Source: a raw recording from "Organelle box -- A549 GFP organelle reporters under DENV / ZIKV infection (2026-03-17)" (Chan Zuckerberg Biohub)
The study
Live human A549 lung adenocarcinoma cells, each well carrying one GFP-tagged marker (NPM1, H2BC21, ACTB, SLC3A2 or G3BP1), were imaged in 3D every 6 h on a spinning-disk confocal, uninfected or after dengue or Zika virus was added. The collection follows organelles and cell shape over time under these conditions.

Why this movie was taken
It is one of nine H2BC21 fields from the Zika well, D2; fields of one well may overlap and are not independent replicates. Dengue and uninfected fields share its display settings. It was not picked for any event. Left: GFP-H2BC21, marking chromatin, an archive maximum projection that may miss part of the cells' depth (gamma 0.7; the brightest parts can saturate). Right: label-free phase of the same field, one plane. No channel shows which cells are infected. Five frames, at 0, 6, 12, 18 and 24 h after the first; filming began a few hours after virus addition (exact delay and dose not given). Scale 0.353 µm per pixel. Cells can move, divide or detach unseen between frames; bleaching, drift and focus are uncorrected.

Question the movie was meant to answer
What, if anything, changes in the number, shape, position and chromatin appearance of the nuclei, and in the cells seen in phase, over 24 h in a Zika-exposed well?

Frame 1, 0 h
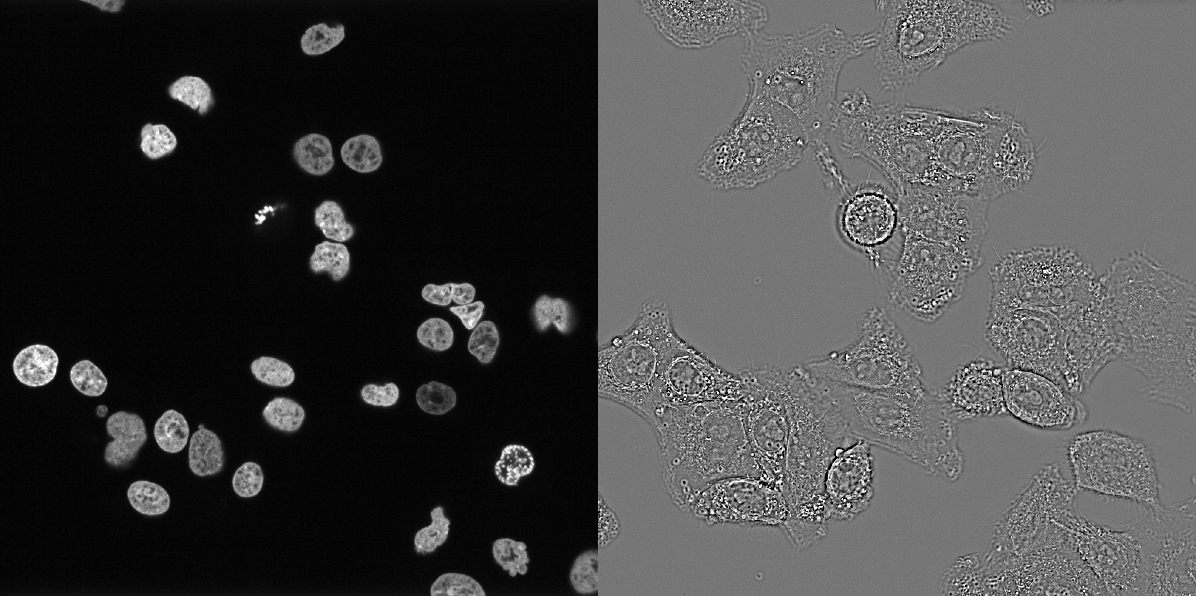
These are A549 lung epithelial cells whose chromatin is marked by GFP-tagged H2BC21, a core histone built into nucleosomes. In interphase it fills the nucleus and leaves dark gaps, mostly nucleoli, while mitosis or cell death packs it into bright masses. Zika is an RNA virus that replicates on ER membranes in the cytoplasm, so any nuclear effect would be indirect. In other work, Zika's perinuclear replication compartments can press nuclei into kidney shapes, and infection can slow division or kill cells. The movie asks whether such changes appear over 24 h.

A few hours after virus addition, most of the roughly 30 nuclei are in interphase, and the phase image shows well-spread, attached cells in loose islands with open space between them. One cell has rounded up around a small, very bright chromatin clump, probably in mitosis, though dying chromatin can look similar. Another nucleus carries many condensed foci inside a still-flat cell; prophase or early death-related condensation could each explain it. Several nuclei are notched or lobed, three are packed tightly together, and a micronucleus-like body lies beside one. A549 nuclei are often irregular, so these shapes cannot be credited to Zika without the uninfected fields. The dimmest nucleus may simply hold less tagged histone.

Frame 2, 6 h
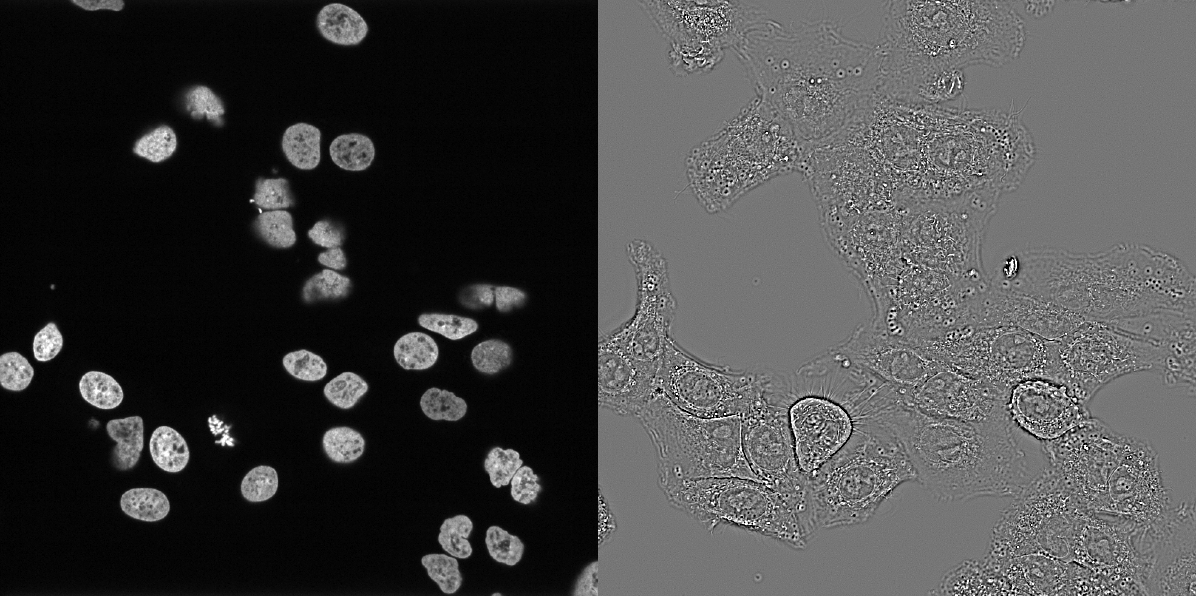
The cells are still cycling, with no sign yet of a general arrest or wave of death. The nucleus with many condensed foci was probably in prophase: a flat cell pair now sits there, with two touching, crumpled nuclei whose chromatin has loosened again, as expected of young daughters. The rounded cell has gone too, and two adjacent nuclei lie in spread cytoplasm near its place, so it probably divided. Tiny bright chromatin specks beside them could be missegregated chromosomes, or remnants if that cell died and neighbours moved in.

Meanwhile another cell in the lower-left island has rounded up, held by fine retraction fibres, and its chromatin is a ragged mass with projecting arms, which fits prometaphase. Nuclei rise from about 31 to 34, though migration across the borders also affects this count. Lobed nuclei and the micronucleus-like body persist. Several nuclei fade at one edge, probably because the projection misses part of their depth.

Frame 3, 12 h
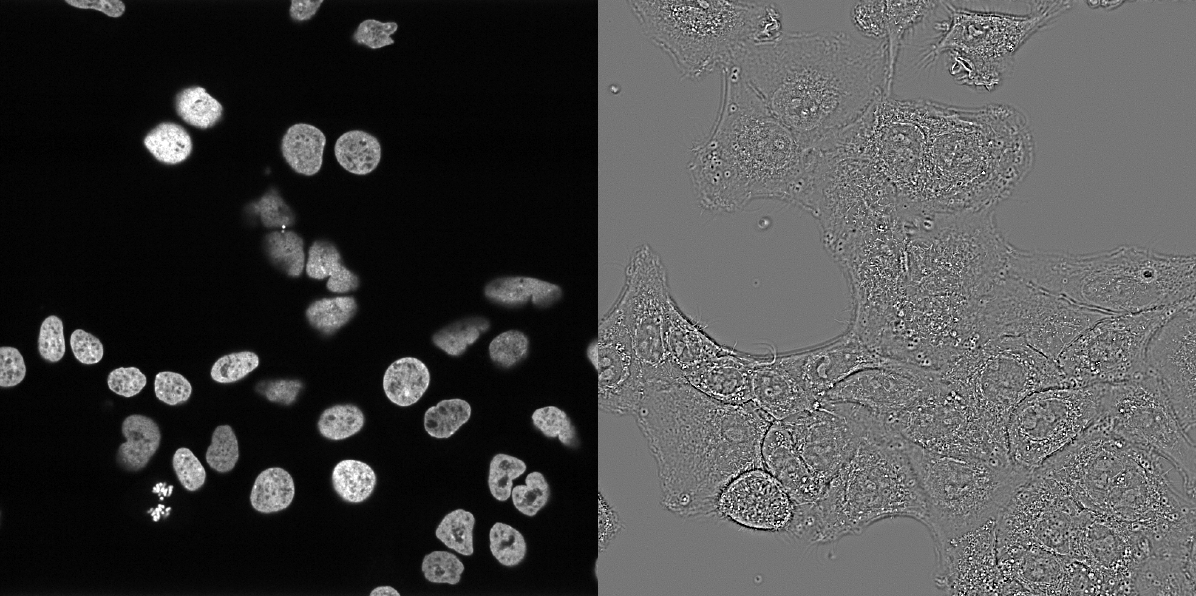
The population is still dividing, so whatever Zika is doing here has not imposed a general block on mitosis. The cell caught condensed at 6 h has left that state: no rounded cell remains at its site, and more interphase nuclei now fill the island. It probably divided, though crowding and migration make its daughters hard to identify. A neighbour has since rounded up, its chromosomes in two ragged clusters with a small piece between them. Early anaphase with a lagging chromosome or incompletely aligned prometaphase could each explain this. Nuclei rise from about 34 to 39, some entering at the borders.

The crumpled daughter pair has smoothed but become deeply indented, so these notches may be a legacy of division rather than of virus. One bright speck persists between the other presumed sisters, consistent with missegregated chromatin. Near the top, a cell appears to have contracted around a notched, uncondensed nucleus; migration, stress or early infection damage are all possible.

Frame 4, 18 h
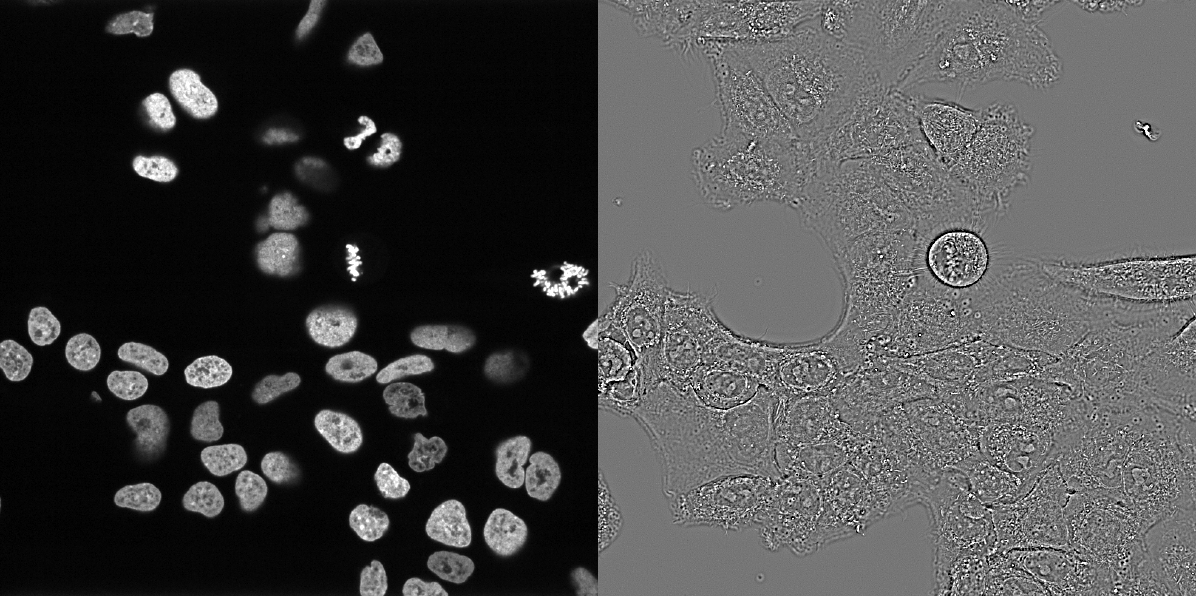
More cells are visibly in mitosis than at any earlier time point. More mitotic figures could also mean slower mitosis, but earlier divisions are being completed, which argues against a population-wide block. One rounded cell has its chromosomes aligned in a metaphase plate, seen edge-on. Another holds chromosomes in an open ring, typical of prometaphase, though its body remains elongated. A third site has two adjacent, compact, bright chromatin masses, probably late-telophase or newly formed daughters. Elsewhere, one large, bright nucleus has been replaced by two, each with about half its GFP-histone, so a division probably passed unseen. Nuclei rise from about 39 to 47, including some at the borders.

The mitotic cell from 12 h probably finished dividing: its island has flattened, with more interphase nuclei and no condensed chromatin. The upper cell that had contracted is spread again, making early death unlikely there.

Two dim, ragged, folded nuclei now lie where one dim, notched nucleus lay at 12 h. Their matching low GFP makes them probable sisters. One folds around a granular mass of cytoplasm seen in phase. Young daughters can be crumpled, but in other cells the Zika viroplasm, the remodelled ER beside the nucleus, makes nuclei concave (PMC8699624); no marker here identifies that mass. At the left border, a compact cell has drawn away from clear, crescent-shaped spaces, through contraction, vacuole formation or enclosure by a neighbour. No nucleus shows clear death-type condensation.

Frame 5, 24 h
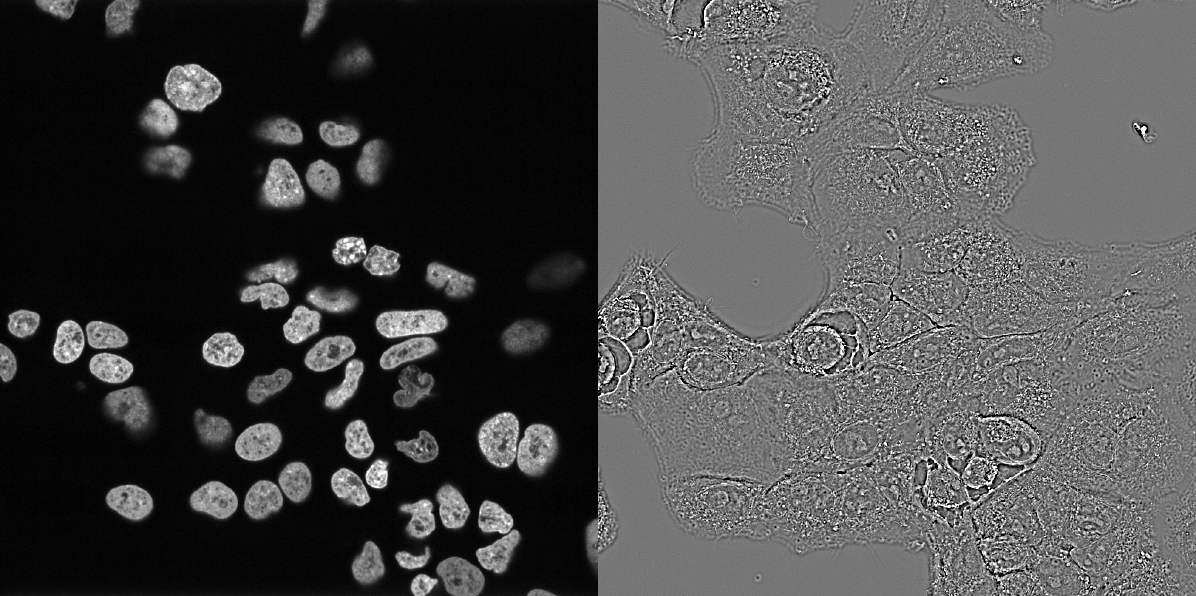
Cell division continues up to this time point, while some nuclei become more distorted and several cells change shape. The metaphase cell probably divided: its rounded body is gone, and two crumpled, foci-rich nuclei lie together in spread cytoplasm near its site. Beside the older sister pair, two large nuclei have each been replaced by two smaller ones with roughly half the GFP-histone, so two more divisions probably passed unseen. The older sisters have enlarged and gained GFP-histone, as expected if they are replicating DNA. The prometaphase ring is gone too, though its daughters cannot be identified. Nuclei rise from about 47 to 56, some at the borders. No clear mitosis remains, but an uninfected field also lacks a definite one at this time.

The two dim sister nuclei have become curled and crescent-like instead of smoothing, so slow re-expansion after division explains them less well. In phase, granular cytoplasm sits at the hollow side of each. That arrangement resembles the Zika viroplasm beside a bean-shaped nucleus in other cells (PMC8699624), but nothing here marks virus. Some other indented nuclei are among the probable new daughters, so division or crowding may explain those.

In phase, several compact cells now lie beside clear, crescent-shaped spaces, suggesting vacuoles, contraction or one cell enclosing another. Two uninfected fields show no clear example at this time and another Zika field does, but each condition is one well. No nucleus shows definite apoptotic fragmentation.

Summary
GFP-H2BC21 sits in nucleosomes, so it follows chromatin through the cell cycle: condensed at mitosis, re-expanding in daughters. In this Zika-exposed field, nuclei rose from about 30 to 56 over 24 h, and loose islands merged into a more continuous sheet. Division probably supplied most of the gain, though some nuclei entered at the borders. One nucleus was condensing at 0 h, and a crumpled pair occupied its place at 6 h. Prometaphase-like chromosomes appeared at 6 h, two ragged chromosome clusters at 12 h, and a metaphase plate and an open prometaphase ring at 18 h. At 24 h, two young-looking nuclei lay near the former plate. No mitosis was definite then, but two large nuclei had each been replaced by two with about half the GFP-histone, so division continued between 18 and 24 h.

One dim nucleus at 12 h was probably the parent of two dim, folded nuclei at 18 h. By 24 h these were curled, each with granular cytoplasm at its hollow side. Compact cells beside clear crescents were seen at the left border at 18 h and in several places at 24 h. Whether Zika caused any of this is unknown.

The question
The movie answers the descriptive question partly, and does not answer whether Zika causes the changes. Nuclear number rises in every frame, and condensed mitotic chromatin at 0, 6, 12 and 18 h argues against a population-wide block. By one automatic count, nuclei increased about 1.9-fold here and 2.1- to 2.4-fold in two uninfected fields; starting density differs and fields of one well are not independent, so this shows no clear slowing. Distorted nuclei become more evident at 18–24 h, but lobed ones exist at 0 h and in uninfected fields, where deep indentation was less common at 24 h. Clear crescents beside compact cells appear at 24 h here and in another Zika field, but no clear example was found in the two uninfected fields. No nucleus shows definite apoptotic fragmentation, although dead cells could detach between frames; wild-type A549 cells kept their confluency for six days after low-dose Zika in other work (PMC7349056). Infected cells are unmarked, perhaps few, and could be hidden by dividing uninfected neighbours. Replicate wells and an infection stain are needed.

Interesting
1. Daughter nuclei may recover their shape slowly. A probable sister pair is crumpled at 6 h, indented at 12 h, mostly oval at 18 h and larger at 24 h, with more GFP-histone per nucleus, as expected if they entered S phase. Confidence is moderate because identity is inferred from position. The dim sisters instead become more curled by 24 h, around granular cytoplasm. This resembles the Zika viroplasm beside a concave nucleus in glioma cells (PMC8699624), but confidence in a viral cause is low. Imaging every 10 minutes with an ER marker, with viral antigen stained afterwards, would separate slow recovery from viral pressure.

2. Some compact cells beside clear crescents might be enclosed by neighbours (entosis). In other cancer cells the host nucleus is typically crescent-shaped around the vacuole (PMC7563411). Here one crescent nucleus lies inside a compact cell and curves around granular cytoplasm, which does not fit a host. Vacuoles or contraction are equally possible. Confidence is low. Membrane labelling in 3D would show whether one cell surrounds another, and viral staining across replicate wells would test a link to Zika.

3. A large, flat cell in the left island probably keeps one lobed nucleus throughout while neighbours increase; a micronucleus-like body lies nearby in several frames. It could be polyploid or arrested before infection. Confidence is moderate for persistence, low for cause. DNA content, EdU uptake and p21 staining would test this.

